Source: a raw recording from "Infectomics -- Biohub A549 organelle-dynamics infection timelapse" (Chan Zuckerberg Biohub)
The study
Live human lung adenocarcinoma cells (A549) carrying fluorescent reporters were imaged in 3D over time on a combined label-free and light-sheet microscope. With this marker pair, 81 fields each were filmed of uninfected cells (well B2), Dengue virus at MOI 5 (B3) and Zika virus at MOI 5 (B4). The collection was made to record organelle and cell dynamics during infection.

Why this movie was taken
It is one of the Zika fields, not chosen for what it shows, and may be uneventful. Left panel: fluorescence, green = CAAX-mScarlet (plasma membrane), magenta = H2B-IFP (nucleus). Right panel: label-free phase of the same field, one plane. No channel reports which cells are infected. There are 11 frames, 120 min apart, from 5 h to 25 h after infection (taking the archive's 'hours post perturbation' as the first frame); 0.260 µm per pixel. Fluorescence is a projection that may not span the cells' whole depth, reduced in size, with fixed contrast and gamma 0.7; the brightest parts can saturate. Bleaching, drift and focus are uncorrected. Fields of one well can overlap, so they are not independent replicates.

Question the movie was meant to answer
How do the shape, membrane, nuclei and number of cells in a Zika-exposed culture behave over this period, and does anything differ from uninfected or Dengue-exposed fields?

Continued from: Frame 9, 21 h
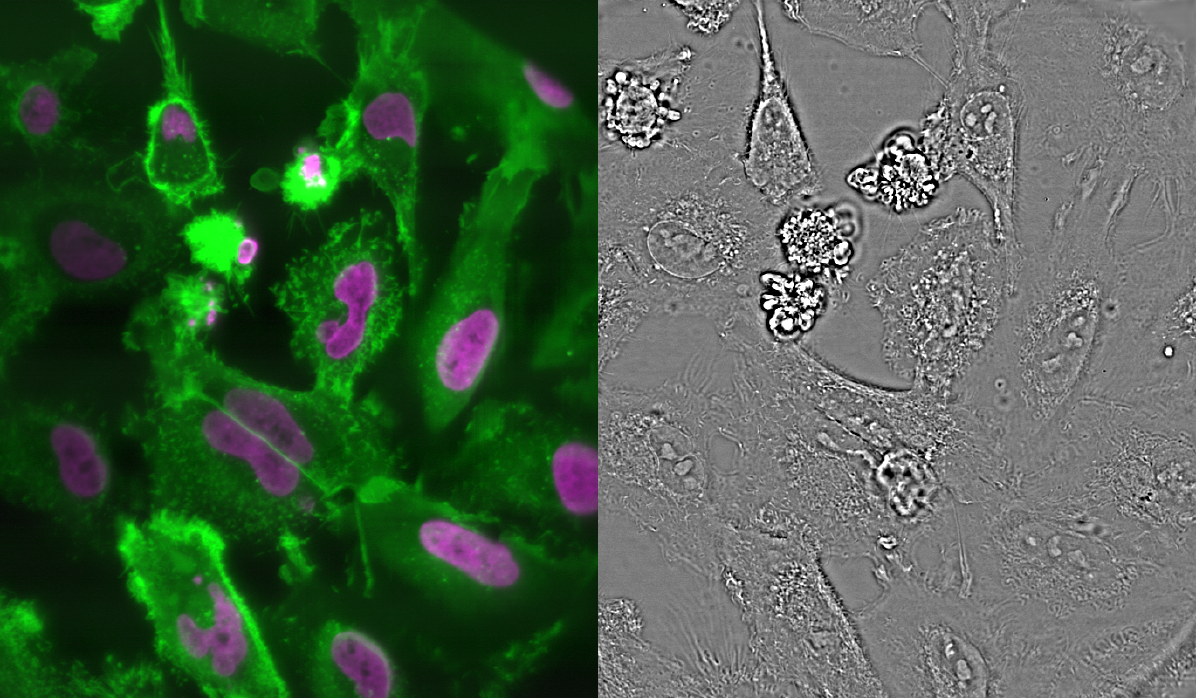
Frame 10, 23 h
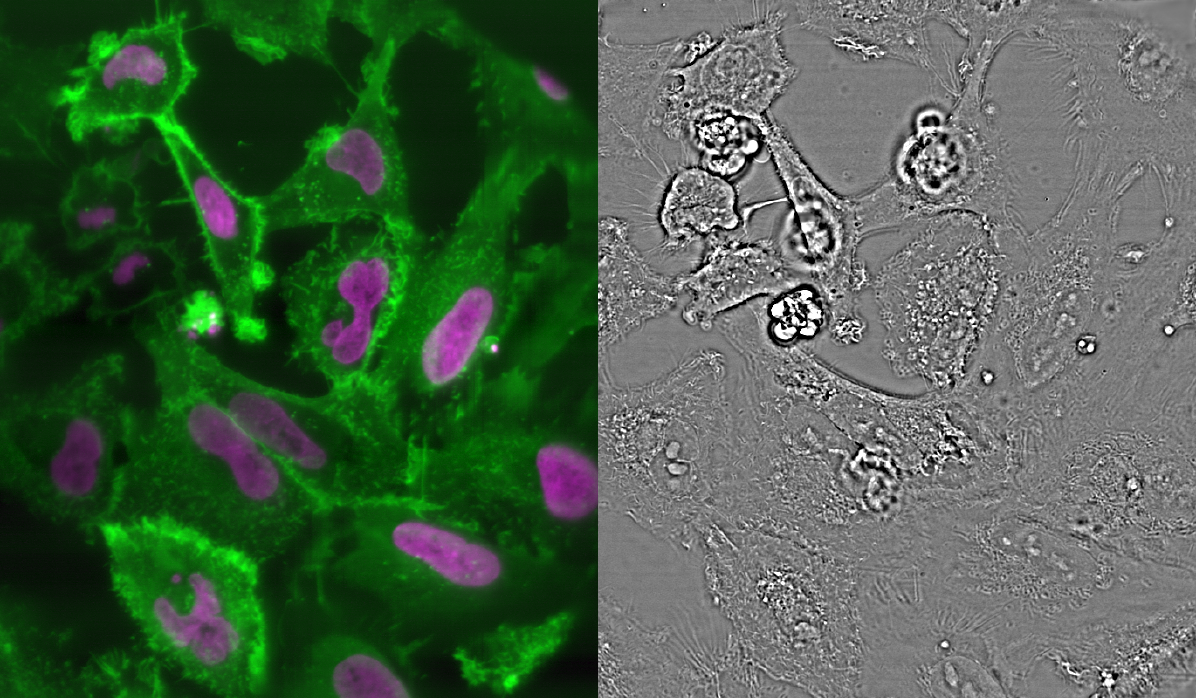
A left-hand cell has probably divided, even as the cells that died beside it are being broken up. Its broad, dim nucleus is replaced by two small, similarly dim bar-shaped chromatin masses in adjacent thin-edged cells, fitting newly segregated daughters with still-compact chromatin. The furrow was missed, but paired intact masses argue against apoptosis, so proliferation continues near the deaths.

Of the three apoptotic bodies, only one still shows chromatin fragments and dense CAAX signal. Phase finds refractile bodies overlying the spindle-shaped cell and the upper right cell without matching bright H2B. The remains may be adhering to or being engulfed by living neighbours, or lie outside the projected depth. These neighbours extend into the vacated space and now touch, so their motility persists.

The fourth blebbed cell has probably died too: its intact nucleus is gone, and a further refractile cluster with only faint chromatin specks lies between the new daughters and their upper neighbour. A small chromatin-bearing body beside the upper daughter of the 11 h division may be shed debris. The multilobed and fragmented nuclei persist in attached cells, further favouring tolerated defects. Injury remains patchy, and nothing ties it to Zika.

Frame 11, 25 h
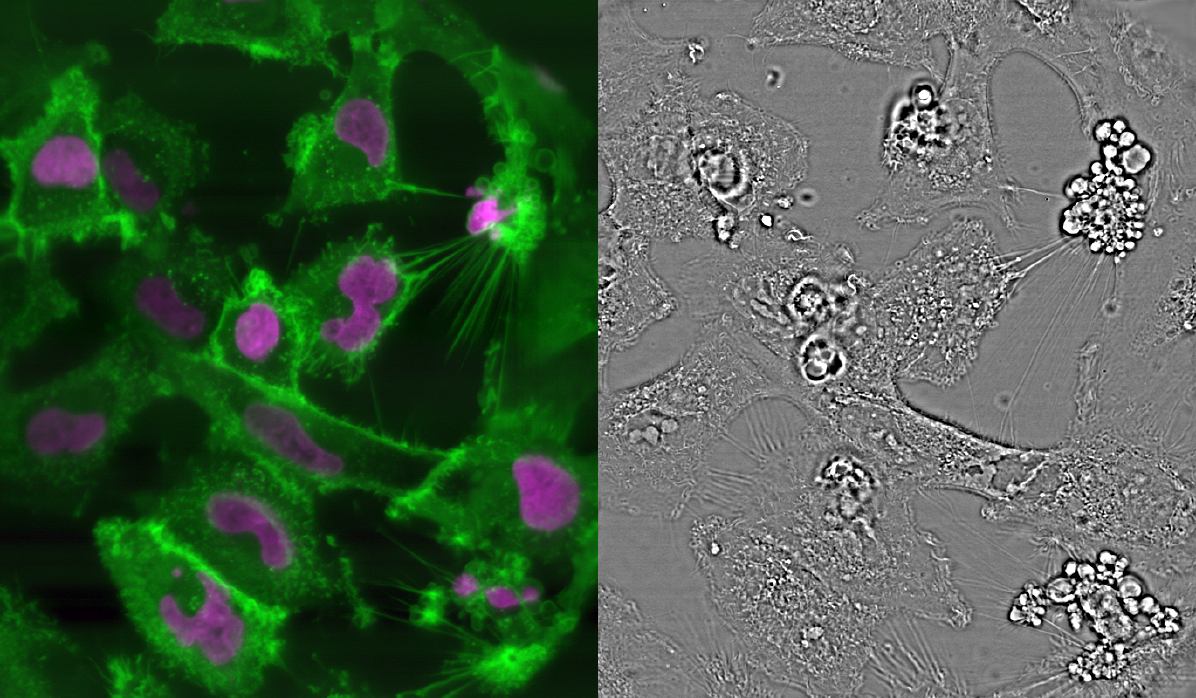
Two more cells have probably died by apoptosis. The flat, oval-nucleus cells at right and lower right, intact at 23 h, are replaced by shrunken clusters of blebs, one with a dense chromatin clump and the other with separate H2B fragments; the lower corpse could instead be the bottom-edge cell, also lost from view. The upper one was probably the upper daughter of the 11 h division, so it died about 14 h after that mitosis. It contracted faster than its adhesions released, leaving a fan of taut retraction fibres across its former footprint and to the multilobed cell.

The left-hand daughters have moved apart and their nuclei have broadened, strengthening the case for a completed division. The paired cells have also separated, and a strongly curved nucleus now lies where the lower one probably moved. The 23 h spindle-shaped cell has probably moved down beside the multilobed cell, compact with a rounded nucleus, near refractile bodies without matching bright H2B, perhaps debris. The multilobed and fragmented nuclei persist, again favouring tolerated defects.

Death has thus spread beyond the first cluster, so purely local stress explains it less well. Zika is a candidate, although this is early for visible death in A549 cells (PMC8265652), and attribution needs an infection marker.

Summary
These A549 cells couple actin-driven protrusion to adhesion and contraction, so they repeatedly spread, retract and exchange neighbours; nuclear shape changes with them. From 5 to 9 h they mostly crawled and remodelled contacts. At 11 h one cell had probably divided, and its daughters had flattened by 13 h. One migrating cell detached, contracted to a membrane-dense oval (15 h), then returned to its neighbours (17–19 h). A lower cell probably entered mitosis at 17 h and may have left it undivided, re-spreading by 21 h with a lobed, fragmented nucleus, although its identity was not followed continuously.

At 21 h three touching cells had probably undergone apoptosis, with collapsed chromatin and surface blebs, and a fourth blebbed cell had probably followed by 23 h. Probable daughters appeared nearby at 23 h. Two more cells had probably died by 25 h, one a likely daughter of the 11 h division, leaving a fan of retraction fibres. Other cells stayed spread and attached, including the multilobed one, so death was late and patchy.

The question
The movie answers partly. Motility and spreading persisted throughout, division probably continued (11 and 23 h), and five or six deaths appeared late (21–25 h); debris at 15 h hints at one earlier. Nuclear abnormalities were present from 5 h, so they cannot simply be credited to infection. Countable nuclei stayed near 13, though cells crossed the field edges.

For comparison, three uninfected fields showed no clear late apoptotic cluster, kept dividing and gained nuclei (3 to 13, 13 to 20, 17 to 20). A second Zika field had a fragmented, blebbed corpse at 21 h and more refractile material by 25 h; one Dengue field probably lost one cell between 19 and 21 h. Refractile area in phase rose from 19 to 25 h in both Zika fields and the Dengue field, but not comparably in controls. Late death is therefore suggestive of an effect of virus exposure, but each condition is one well, densities differ, and no marker identifies infected cells. It is also early: in A549 cells at MOI 1, visible death was reported after 24 h (PMC8265652).

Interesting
1. The first apoptotic cluster included cells with dense CAAX signal and contracted shapes at 15 h. Poor spreading, high reporter load or shared infection might predispose cells to die; contact signalling is another possibility. Confidence is low, since flatter, dimmer cells died by 25 h. Track CAAX intensity, spread area and fate across all wells, with a caspase reporter and unilluminated controls.

2. Several nuclei are curved or indented late (21–25 h), as in the second Zika field, and the kidney-shaped one faced a CAAX-puncta-rich pocket at 15 h. In other cells, Zika-remodelled ER makes nuclei bean-shaped by 24 h (PMC8699624), but notched nuclei also occur in the uninfected fields, and Golgi, centrosome or contraction could press on them. Score curvature blind against control wells, then stain for viral NS proteins, ER, Golgi and centrosomes.

3. Refractile bodies lie over living cells after the deaths (23–25 h), and an earlier one lost most of its chromatin signal while riding on the paired cells, suggesting that neighbours engulf corpses and might take up virus with them. Confidence is moderate for contact, low for uptake. Use pH-sensitive corpse labelling, 3D membrane sections and phosphatidylserine blockade.

